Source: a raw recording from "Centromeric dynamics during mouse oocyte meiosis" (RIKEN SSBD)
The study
Confocal time-lapses of mouse oocytes in meiosis, on SUMO, PIAS ligases (SUMO ligases), Sgo2 and PP2A at centromeres, and on centromeric cohesion.

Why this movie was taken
It is one of several recordings of oocytes expressing PIAS1 fused to CENP-C, a centromere protein; others express mNeonGreen-CENP-C without PIAS1. The design suggests a test of placing PIAS1 at centromeres, with CENP-C alone as the control, but the record does not say so. Green is mNeonGreen-PIAS1-CENP-C; magenta is H2B-mCherry (chromosomes). There is one fluorescence panel and no transmitted light. Each frame is a maximum projection of 10 planes 2.7 µm apart, so depth is lost and objects at different heights can overlap. 0.068 µm per pixel, field 30 µm; 44 frames about 20.1 min apart, 0 to 862.4 min. The meiotic stage at the first frame is not recorded, and no treatment time is given. 17 frames are missing and black. Jumps of the whole field are probably the microscope re-centring on the chromosomes. Images are smoothed, gamma 0.8, with one fixed contrast per channel for this movie alone; a weak channel can show mostly background, and bleaching is uncorrected.
Question the movie was meant to answer (inferred): in an oocyte expressing PIAS1 fused to CENP-C, where is the fusion, and how do its signal and the chromosomes behave over time?

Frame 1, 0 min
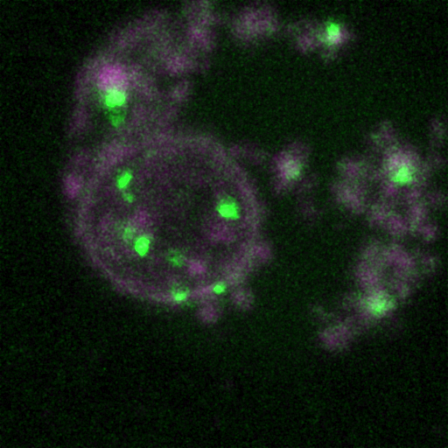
The oocyte appears to be in prophase I arrest, its chromosomes still decondensed inside an intact nucleus (germinal vesicle). H2B marks diffuse strands and a rim about 12 µm across, most likely chromatin wrapped around the nucleolus, with a partial second arc beside it, rather than compact bivalents. The envelope itself is unlabelled, but a soluble pool of the fusion fills the space between the chromatin, about two to three times brighter than the cytoplasm beyond a curved border, so the nucleus probably still holds its contents.

A mouse oocyte holds 20 bivalents, homologous pairs joined by crossovers and cohesin. On resuming meiosis, it normally breaks down the envelope, condenses the bivalents, builds a spindle and separates homologues at anaphase I. Sister centromeres stay joined because Sgo2 recruits PP2A, which keeps centromeric cohesin resistant to separase. The fusion probably uses CENP-C to hold PIAS1, a SUMO ligase, at centromeres, testing whether local SUMOylation alters this protection or chromosome behaviour.

The fusion already sits in roughly a dozen foci of unequal size, on the nucleolar rim and on outlying chromatin, several beside dense H2B patches. That is far fewer than the 40 centromeres expected, so many are probably clustered at shared chromocentres, although projection could merge some. Foci apparently inside the rim may lie on the nucleolus's upper or lower surface. SUMO itself is not reported here.

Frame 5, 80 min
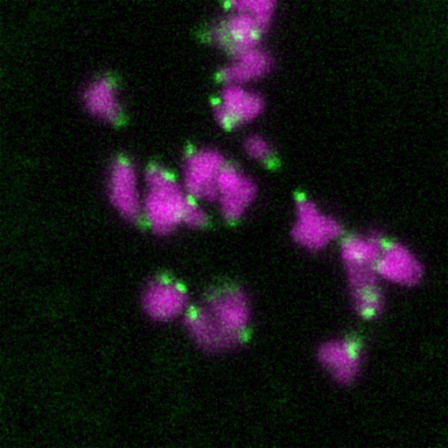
The oocyte has resumed meiosis and is now most likely in early prometaphase I. Its diffuse chromatin has condensed into compact, intensely H2B-labelled bivalents, and the perinucleolar rim is gone, as expected when rising CDK1 activity drives condensin loading, nucleolar disassembly and envelope breakdown. The soluble nuclear pool of the fusion has gone too: the space between the bivalents is now no brighter than the cytoplasm around them, as expected once the envelope stops holding it in. The breakdown itself fell between these frames.

The large fusion foci have given way to more numerous, smaller ones at bivalent tips and edges. This supports the earlier reading of clustered centromeres: chromocentres have come apart, and mouse centromeres lie near chromosome ends. Dividing each cluster's signal probably explains much of the dimming, though bleaching could add to it. The fusion therefore stays at centromeres through condensation.

One elongated bivalent carries foci at opposite ends, as paired homologues should, while a rounder one has two side by side. With no shared axis or plate, most bivalents are probably not yet stably bioriented. Some chromatin reaches the field edge, so not all 20 may be visible.

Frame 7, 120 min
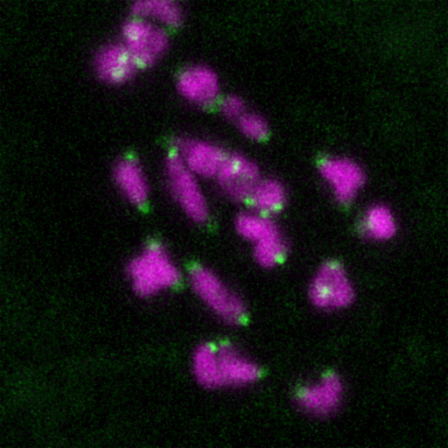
The oocyte is still in prometaphase I, and its bivalents are rearranging and starting to come under tension. They have changed neighbours so much that most cannot be followed individually, a sign of active transport rather than drift, probably by microtubules and motors of the forming spindle (unlabelled here). At 100 min many surrounded a chromosome-poor centre, but by 120 min bivalents occupied it. Projection or rotation could contribute to that change.

Several bivalents are now slender with fusion foci at opposite ends, and at least four share a similar tilt. This suggests that homologous centromeres are being pulled apart along an emerging spindle axis while crossovers and arm cohesion hold the pair together. Others remain round or triangular with foci close together, and no plate has formed. In other mouse oocyte studies, stable attachment takes hours, so this mixture is expected.

The fusion remains at bivalent ends, so PIAS1-CENP-C has not prevented apparent stretching. Its foci look somewhat dimmer, but bleaching or depth could explain that.

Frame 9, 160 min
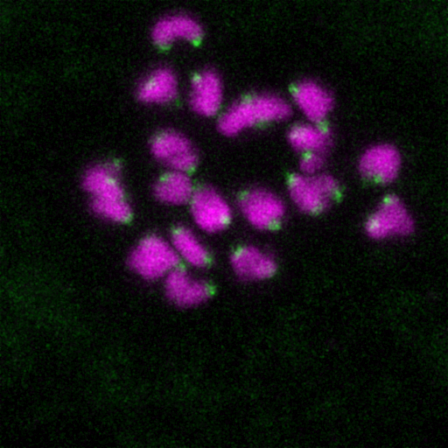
The oocyte remains in prometaphase I, and the stretching seen earlier has not been sustained. At 120 min the longest slender bivalents held their fusion foci about 5 µm apart, whereas clear pairs now lie nearer 3 µm apart on shorter, plumper bodies. Early attachments have probably been released or are being corrected, although tilt in depth or further compaction could also shorten them.

Orientation is nevertheless more widely shared, with at least four bivalents having foci at opposite ends along a similar diagonal. One long bivalent lies across this axis with foci on opposite flanks near its middle, as expected if a crossover near the centromeres leaves the arms projecting sideways. A horseshoe-shaped bivalent with both centromeres facing the same way is probably not bioriented.

About 18 or 19 bodies are visible, close to the expected 20, loosely surrounding a chromosome-free area. This could be an early belt around the unlabelled spindle; a prometaphase belt at the rim of the future equator is known from mouse oocytes (PMC12457643). No plate has formed. The fusion remains centromeric, but its focal signal is down to about two-thirds of its 80 min value. In oocytes expressing CENP-C alone and filmed the same day, foci lost only about 6% over comparable intervals, so some of the PIAS1 fusion is probably leaving its centromeres, not only bleaching.

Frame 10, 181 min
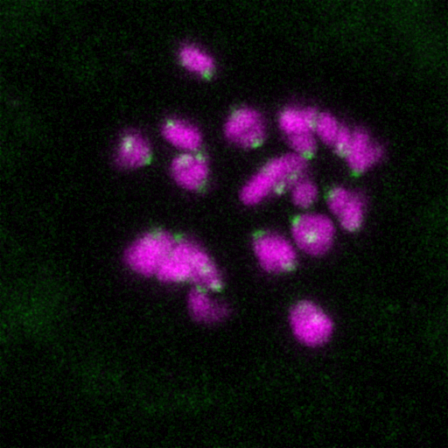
The oocyte is still in prometaphase I, its bivalents changing partners and position without gathering into a plate. Neighbourhoods have reshuffled within 20 min: several bodies now overlap in a cluster, while single bivalents lie apart on either side of the group. This is too uneven for whole-field drift and probably reflects microtubule forces on unstable attachments, although projection may create some overlaps.

The common diagonal has survived this reshuffling. At least four bivalents hold fusion foci at opposite ends along it, so the spindle axis is probably persisting while individual attachments turn over. Their foci remain about 2.5–3 µm apart, showing no renewed stretching.

The long bivalent, if it is the same one, now has two foci near the same flank rather than on opposite flanks. It may have rotated or lost biorientation, but one focus could belong to the body beside it. The horseshoe can no longer be identified. The fusion stays centromeric, its foci slightly dimmer again, by roughly a tenth.

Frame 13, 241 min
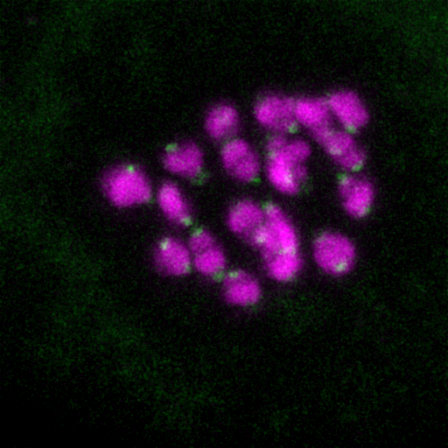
The oocyte is still in prometaphase I. Its bivalents have drawn together and more of them share the spindle axis, but they have not congressed to a plate. The group has shortened along the shared axis from about 22 to 15–16 µm as outlying bivalents rejoined it, while the overlapping cluster has loosened into separate bodies. Across that axis it still measures about 18 µm, so it is now wider than it is long, as a group gathering toward an equator would be. Chromosome transport toward the middle of the spindle is the likely cause, although spindle rotation could also contribute.

At least five bivalents now hold fusion foci at opposite ends along the persistent diagonal. Several lie nearly end to end along it, a centromere of one beside that of the next, whereas a plate would set them abreast. Alignment of individual bivalents is therefore ahead of congression.

Clear foci pairs remain about 2.3–3.2 µm apart, with no renewed stretching and no homologue separation seen. The long crosswise bivalent can no longer be identified. The fusion remains centromeric.

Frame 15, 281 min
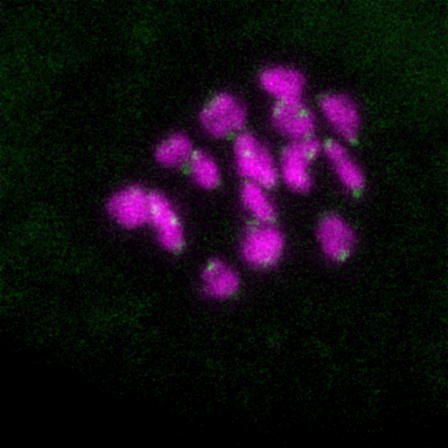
The oocyte is still in prometaphase I. Tension has probably returned across some bivalents, but they have not gathered much further toward a plate. A slender bivalent at one side of the group now holds its fusion foci almost 4 µm apart, and its two nearest neighbours along that side span about 3.2–3.5 µm, compared with 2.3–3.2 µm for clear pairs at 241 min. All three lie along the persistent diagonal. Narrowing of the slender one favours real pulling by spindle microtubules, although less tilt in depth would also lengthen it.

Congression has barely advanced over this interval: the group is about 14–15 µm along the shared axis and still 17–18 µm across it, with bivalents lying end to end. Roughly 15–16 bodies are distinguishable, probably because some overlap. With breakdown inferred before 80 min, the missing plate need not mean a delay.

The fusion remains centromeric, but its foci have lost about another quarter of their signal since 241 min and hold roughly a third of their 80 min value, while H2B is unchanged. CENP-C alone keeps most of its signal over 200 min in sister recordings, so gradual loss of the fusion from centromeres is likelier than bleaching alone. No homologue separation is visible.

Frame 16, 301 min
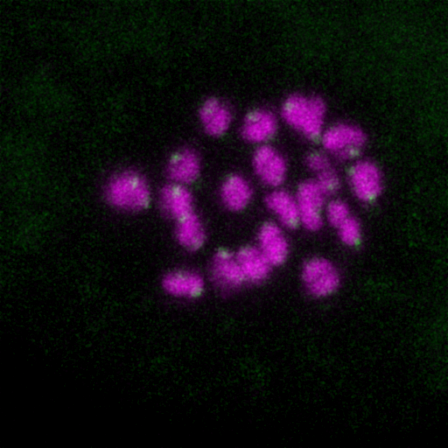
The oocyte is still in prometaphase I, and the tension inferred at 281 min has again not held. A slender, waisted bivalent on the same side, probably the most stretched one from before, now spans only about 3 µm. Other clear foci pairs along the persistent diagonal lie about 2–2.7 µm apart. This repeated lengthening and shortening suggests that attachments form and are then released or weakened, although tilt in depth could contribute.

The bivalents have also changed neighbours: the end-to-end column in the middle has broken up and single bodies have spread apart. About 19–20 can now be distinguished, supporting overlap as the reason for the earlier low count and indicating that homologues remain paired. The group is now about 18–19 µm across, with no plate and no narrowing along the axis. At least five bivalents keep the shared tilt, while one at the margin lies across it.

The fusion remains centromeric, but several bivalents show no distinct focus. Depth may hide some; continued loss of the fusion from centromeres would also thin them out.

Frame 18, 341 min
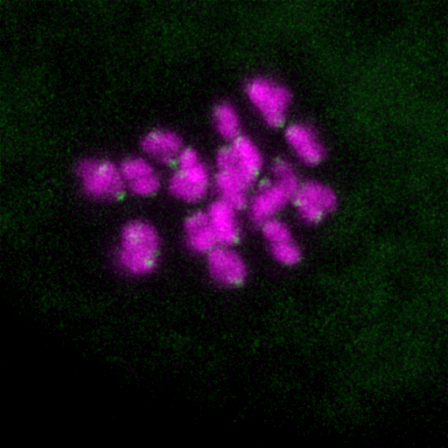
The oocyte is still in prometaphase I. Its bivalents have moved inward and more of them are now bioriented, but they have not formed a plate. Bodies now crowd and overlap in the chromosome-poor centre seen at 301 min, and the group spans about 14–15 µm along the shared axis, down from about 16. That is barely less than its 241 min extent, so congression has probably advanced little overall.

At least seven bivalents lie along the persistent diagonal. A triangular one at the margin, recognizable from 301 min, has kept its shape, tilt and foci spacing of just under 3 µm, suggesting that at least one attachment is lasting. Most other clear pairs lie about 2–2.6 µm apart, with no renewed stretching. One elongated body still lies across the axis, unless it is two overlapping bivalents.

The fusion remains centromeric. A few foci sit just beyond the H2B edge, as expected if centromeres lead under poleward pull. About 17–19 bodies are distinguishable, with no homologue separation visible.

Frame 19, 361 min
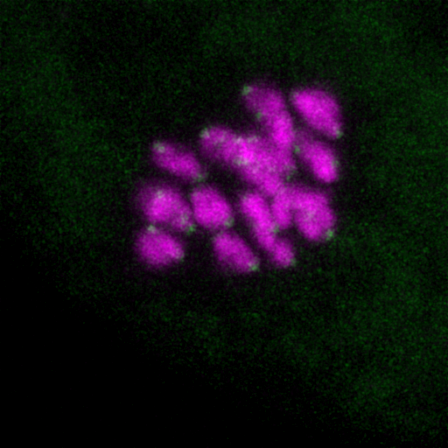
The oocyte is still in prometaphase I, but biorientation has spread: at least eight bivalents now lie along the common diagonal, and the body lying across it at 341 min is no longer evident. The axis itself seems to have turned slightly, perhaps as the unlabelled spindle rotated.

Tension has probably risen again across some bivalents. One slender marginal bivalent holds its fusion foci about 3.5 µm apart and another nearly 4 µm, whereas most clear pairs spanned 2–2.6 µm before, although less tilt in depth could contribute. Others remain at 2.5–3 µm.

Congression has begun to follow. Scattered bivalents have drawn closer together, several now lie abreast, and the group has shortened along the axis from about 14–15 to 12–13 µm while staying about 17 µm across it. Bodies still lie end to end in places, so there is no plate yet, and no homologue separation is visible.

The fusion stays centromeric, and its foci are about as bright as at 341 min. They look clearer at many tips mainly because more bivalents now show their ends in profile, not because signal has returned.

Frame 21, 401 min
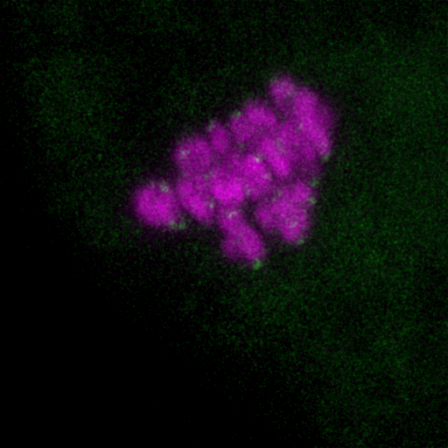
The oocyte is still in prometaphase I, but congression has now probably moved forward rather than just fluctuating. The gaps between bivalents have closed, and the group has shortened to about 10 µm along the shared axis, from 12–13 µm at 361 min and less than at any earlier time measured. Across the axis it has also narrowed, from about 17 to 14 µm. Bivalents along one flank now stand abreast, several with a fusion focus on their outer, presumably poleward, side, and more foci line the opposite flank. This suggests a broad band forming across the unlabelled spindle. It is still two or three bodies deep, so it is not yet a metaphase plate, and spindle tilt could contribute to the shortening.

One waisted body has foci about 3.7 µm apart, consistent with tension unless two bivalents overlap there. Overlap also prevents a reliable count, but no homologue separation is visible. The fusion remains centromeric, but its foci have lost about 40% of their signal in this interval while H2B fell only about 15%. In oocytes with CENP-C alone the foci stay bright to the same time and beyond, so this is probably continuing loss of the PIAS1 fusion from centromeres, with depth adding to it.

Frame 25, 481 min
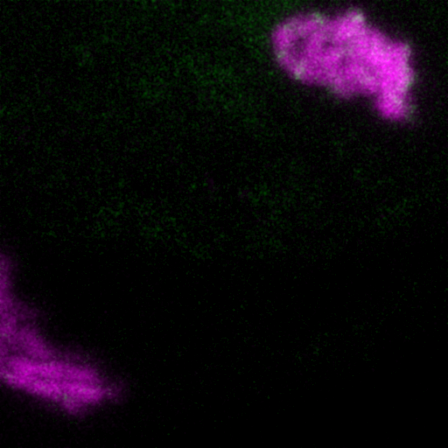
The oocyte has gone through anaphase I and is now probably in late anaphase or telophase. Its chromosomes form two compact masses roughly 28 µm apart, one cut by the field edge, with no obvious lagging chromatin in the gap. Homologue separation probably followed APC/C activation and separase cleavage of arm cohesin. Plate formation and anaphase onset fell within the unseen 80 min, and cytokinesis or polar body extrusion cannot be judged here.

Both masses are elongated across the line joining them, as expected for sets pulled to opposite poles. That line is nearly perpendicular to the earlier diagonal, so the spindle probably rotated, unless the earlier axis was misread.

Fusion foci persist around the visible mass but are hard to see on the other, perhaps because of depth. PIAS1-CENP-C at centromeres therefore did not block separation into two sets. Chromosomes are too tightly packed to tell whether sister centromeres stayed joined, the key test of Sgo2–PP2A protection.

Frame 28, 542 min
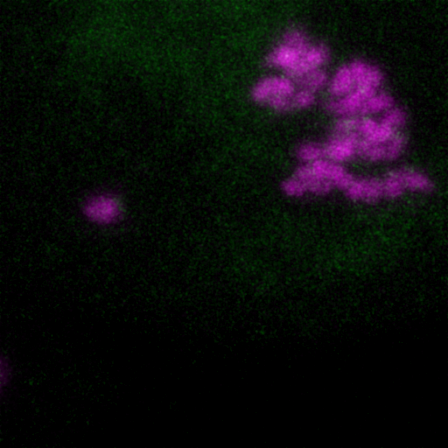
The oocyte has probably entered prometaphase II, as its cytoplasmic spindle forms again without an intervening S phase. The compact mass from anaphase I first loosened into rods and rounded bodies, with at least four lying apart from the main group. By 542 min most had drawn into an irregular cluster about 12 µm across, but one stays roughly 10 µm away. The loosened set and this isolated body lie in the fusion's cytoplasmic haze, so they probably belong to the egg; the other set, almost out of the field, sits where there is hardly any haze and is probably the polar body's.

Regathering suggests microtubule-driven congression, but no metaphase II plate has formed. The scatter could reflect ordinary unaligned dyads (sister chromatid pairs), or single chromatids freed because centromeric cohesin lost Sgo2–PP2A protection. Slender rods and isolated bodies make the second possibility worth considering, but overlap and missing paired foci leave it unresolved. Two other oocytes expressing the fusion scatter their chromosomes in the same way after the first division, so this is not peculiar to one cell.

The fusion is only faintly detectable on a few bodies, including the isolated one's flank. Its focal signal has more than halved since 481 min, down to the level of specks elsewhere in the cytoplasm, whereas H2B fell by about a fifth. Exit from meiosis I has therefore probably been accompanied by further loss from centromeres.

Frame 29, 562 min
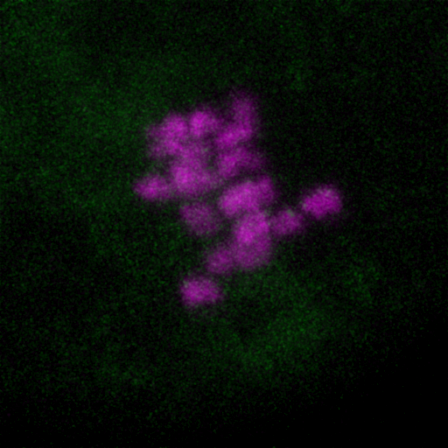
The oocyte is still probably in prometaphase II, and its chromosomes have loosened rather than continuing toward a plate. The crowded cluster has opened into more distinct bodies: it is no longer than before, about 14 µm, but has widened from roughly 10 to 12 µm in its shorter direction, with two bodies at its margins standing apart. The regathering seen at 542 min has therefore not progressed to alignment, probably because microtubule attachments are still unstable, although spindle rotation could also expose separate bodies.

The body that lay 10 µm away is no longer visible there. It may have rejoined the group, but the field has shifted enough that it could now lie outside it, so congression cannot be claimed.

About 14–15 bodies can be distinguished, many rounded and 2–2.5 µm across. That gives no positive sign of wholesale separation into 40 chromatids, but overlap leaves some premature separation possible. The fusion remains faintly detectable, most clearly at the edge of a small body near one outlier. No paired foci are resolved, so sister cohesion remains untested.

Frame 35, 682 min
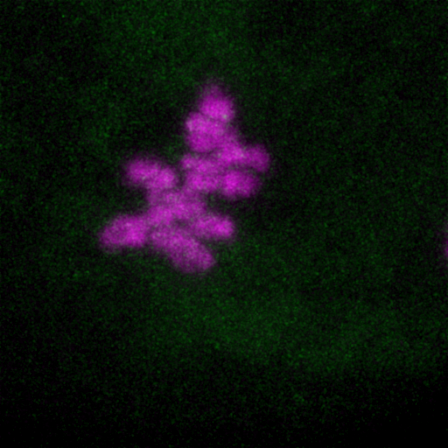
The oocyte built a metaphase II-like plate, but the chromosomes have not held it. By 582 min they had congressed into a band about 11–12 µm long and 6–7 µm wide, with one elongated, two-lobed body outside it. This speed suggests that spindle rotation exaggerated the scatter at 562 min. By 642 min many rods lay parallel across the band, as expected if sister centromeres are pulled toward opposite poles. Bodies then strayed from both flanks; the band broadened by 662 min and is now a crooked group about 11 by 13 µm.

Attachments are probably unstable, although renewed rotation could distort the band. Weakened centromeric cohesion remains possible, since single chromatids cannot biorient normally, but two-lobed bodies could equally be intact, stretched dyads. The chromosomes have not divided into two sets, so this is not anaphase II.

The fusion is barely above background on a few bodies, leaving sister pairing unresolved. A sliver of chromatin at the field edge, about 18 µm from the group, lies on the opposite side from where the polar body's chromatin left view. Unless the oocyte has turned, it is more likely a stray egg chromosome.

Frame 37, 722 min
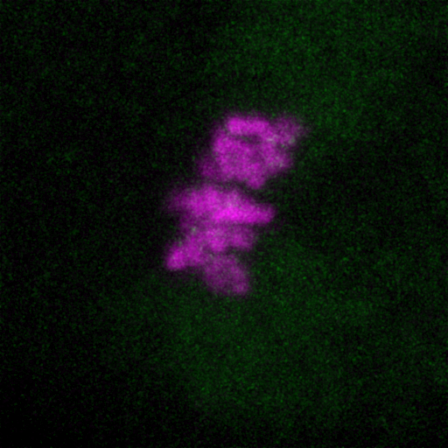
The oocyte has pulled its stray chromosomes back into a metaphase II-like band, so the loss of the plate described at 682 min was temporary. By 702 min most bodies had already regathered into a tilted column about 14 µm long, many as rods lying across it. Two others lay in a row off one flank, the farther about 7 µm out. By 722 min that flank was clear and the band was about 12–13 µm long, though still uneven and gapped.

The strays probably congressed as microtubule attachments were corrected, although a move in depth or spindle rotation could also hide them. Whether the row was two dyads, separated chromatids or one stretched pair is unclear, so cohesion remains untested.

The farther stray carried a faint fusion focus on its outward edge, as expected for a centromere facing a pole. Another rounded body lay beyond the opposite flank at 702 min, about 17–18 µm from the band and cut by the field edge, where a sliver of chromatin had shown 20 min before. It carried a fusion focus and was surrounded by cytoplasmic haze as strong as that around the band, so it is more likely a chromosome lost from the egg's spindle than polar body chromatin, unless haze above or below it misleads. The field shift accounts for its absence at 722 min. The fusion therefore persists at some centromeres, with weak foci also in the band.

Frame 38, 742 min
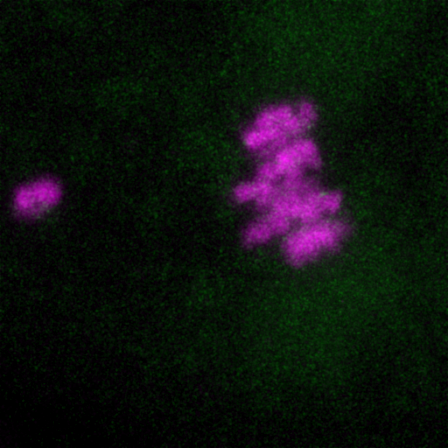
The oocyte has kept its metaphase II-like plate through another 20 min, and the spindle has probably rotated as a unit. The band and the rods lying across it have both turned roughly 30–35° in the same direction, as expected if microtubules hold most chromosomes. The band is about 11 µm long, with no new strays close to its flanks and several rods parallel, but its edges are ragged, so alignment remains imperfect. No anaphase II separation is visible.

An isolated body is in view about 17 µm from the band, but on the opposite side from the one at 702 min. A 30–35° turn cannot carry one body round to the other flank, so this is probably a second stray, and the first would now lie outside the field. It is on the side where an isolated body lay at 542 min, but holds about twice as much chromatin area, so it need not be the same one. Two strays, each out along the line through both flanks of the plate, would fit chromosomes left near or beyond opposite spindle poles. It is two-lobed, about 3 µm across and close to the size of one or two band chromosomes, so a whole dyad is more likely than a single chromatid.

The fusion gives only weak foci, the clearest beside a rod tip at one flank. Sister pairs remain unresolved.

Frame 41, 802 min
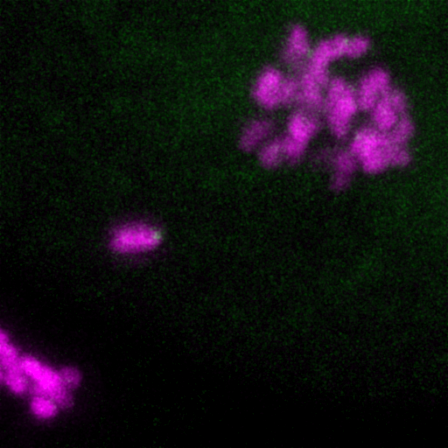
The oocyte's metaphase II-like chromosomes no longer form a narrow band, though it may still have a plate, now seen nearly along the spindle axis. The group is about 11–12 µm across in both directions, matching the former band's length, with bodies around small gaps as in a face-on plate. Spindle rotation could explain this, but the hooked extension and loose marginal bodies also fit renewed scatter. They have not separated into two clear sets, so there is no sign of anaphase II.

A larger, clumped chromatin mass, probably the first polar body's, is now in view at the field edge. The isolated body lies apart from it, about 15–16 µm from the egg's group, making the polar body reading less likely for that body and a stray chromosome more likely. It is a rod about 3.5 µm long with one fusion focus at the end facing the egg's group, fitting a mouse chromosome's near-terminal centromere. Unresolved sisters in a dyad or a single chromatid could look the same, so loss of cohesion remains unproven. The fusion still marks this centromere.

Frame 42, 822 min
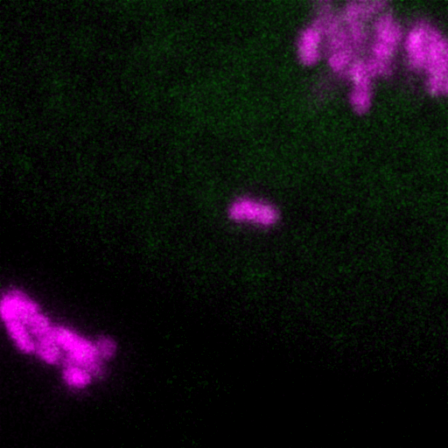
The stray chromosome has moved within the oocyte, making it still more likely to belong to the egg than to the polar body. The polar body's chromatin keeps its clumped shape, so its shift mainly reports field movement. Relative to that mass, the stray has travelled about 5–6 µm, mostly sideways, and their separation has grown from about 10 to 13 µm. It now lies well inside the cytoplasmic haze of the fusion. It has not clearly approached the egg's chromosomes, whose nearest bodies remain about 10 µm away, so this could be cytoplasmic flow or oocyte rotation rather than congression.

The stray remains a slightly bent rod about 3.5 µm long, with no sign of dividing. Its fusion focus is no longer distinct, perhaps through depth or bleaching, so sister cohesion remains untested.

The egg's main group is cut by the field edge. It spans at least 10 µm, with rods projecting from its border and a small gap beside one marginal cluster. Neither a restored plate nor anaphase II can be judged from this portion.

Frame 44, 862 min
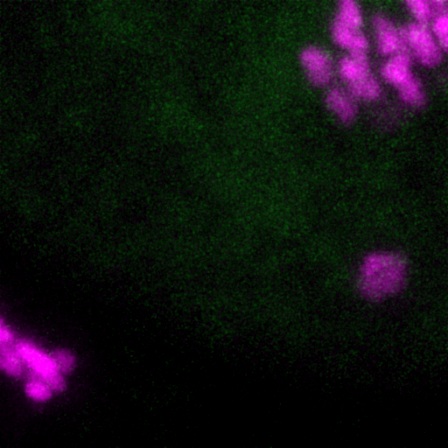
The oocyte ends the recording probably still in metaphase II. Its chromosomes again look plate-like: their rods have become distinct and share one tilt, and the visible group runs across that tilt as a band about 6–7 µm wide. This suggests that spindle microtubules hold most of them on a common axis. The field edge cuts the group, so its full shape and any anaphase II cannot be judged.

The stray chromosome has not joined them. At 842 min it was still a rod, with a fusion focus back at one end, so depth or orientation rather than bleaching probably hid it at 822 min. By 862 min a rounder, dimmer body about 3 µm across lies about 9 µm from the rod's last position, continuing its sideways course and some 6–7 µm farther from the polar body, yet still about 9 µm from the egg's chromosomes. It carries nearly the same total H2B signal as the rod, so it is probably the same chromosome turned or partly out of focus, carried past the spindle rather than toward it; the body seen on the other side of the plate at 702 min remains a possible alternative.

The fusion permitted two meiotic divisions' worth of congression but only one visible separation. Sister cohesion remains unresolved.

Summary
The oocyte resumed meiosis, completed one visible division and re-formed a plate-like array. At 0 min its chromatin was decondensed around the nucleolus, with PIAS1-CENP-C in about a dozen foci, probably clustered centromeres, and a soluble pool filling the nucleus. By 80 min that pool was gone and it had condensed bivalents, with smaller foci at their ends, so the envelope broke down in between. From 120 to 361 min, bivalents increasingly shared one axis, and their changing stretch suggests attachments were made and released. By 401 min they formed a broad band, about 10 µm along that axis. Homologues probably separated in the unseen interval before 481 min, when two masses lay nearly 30 µm apart. Crossovers and arm cohesion normally hold homologues together until separase acts, while Sgo2–PP2A protects sister centromeres.

The egg's chromosomes scattered at 522–562 min, formed a metaphase II-like band by 582 min, lost it by 682 min and regained it by 722 min. They probably ended in metaphase II, with one or two likely stray chromosomes apart. No anaphase II was seen.

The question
The movie answers this partly. The fusion is centromeric: clustered at 0 min, then at bivalent ends from 80 to 401 min, most clearly as opposite pairs at 241 min. Its focal signal fell about sixfold between 80 and 401 min and was near background after anaphase I; one focus marked the stray chromosome at 802 and 842 min, but none is clear at 862 min. The chromosomes condensed, bioriented and separated once (by 481 min), so the fusion did not block these steps. Two other oocytes with the fusion also divided once, whereas three expressing CENP-C alone showed no anaphase through the end of their recordings (742–873 min).

Its effect on cohesion is not answered. SUMO, Sgo2, PP2A and cohesin are unlabelled and sister centromeres are unresolved. Because the CENP-C-only oocytes never reached meiosis II, they give no control for the later instability, which cannot be attributed to PIAS1.

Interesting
1. PIAS1-CENP-C fades from centromeres while H2B stays bright and the fusion's cytoplasmic haze rises. The same loss occurs in two other oocytes with the fusion but not in three with CENP-C alone, so bleaching alone is unlikely. It could mean that PIAS1 promotes the fusion's release or turnover; confidence is moderate, since expression level is uncontrolled. A ligase-dead PIAS1 fusion, photobleaching recovery and CENP-C immunostaining would test this.

2. Isolated chromatin bodies lay about 17 µm off the metaphase II plate, on one side at 702 min and on the other at 742 min, the latter probably the rod followed to 842 min. They could be two lost dyads or freed chromatids, making the egg aneuploid. That at least one is a stray is likely, because it lies in egg cytoplasm apart from the polar body; that there are two is moderately likely. Chromosome spreads with centromere counts, and a membrane marker over a wider field, would test this.

3. Centromere pairs lengthened and shortened repeatedly: about 5 µm at 120 min, 3 at 160, up to 4 at 281 and 2–3 at 301. This could be attachment correction, with moderate confidence because depth is lost and early bivalents also compact. Tracking pairs in three dimensions with labelled microtubules, with and without Aurora B/C inhibition, would test it.

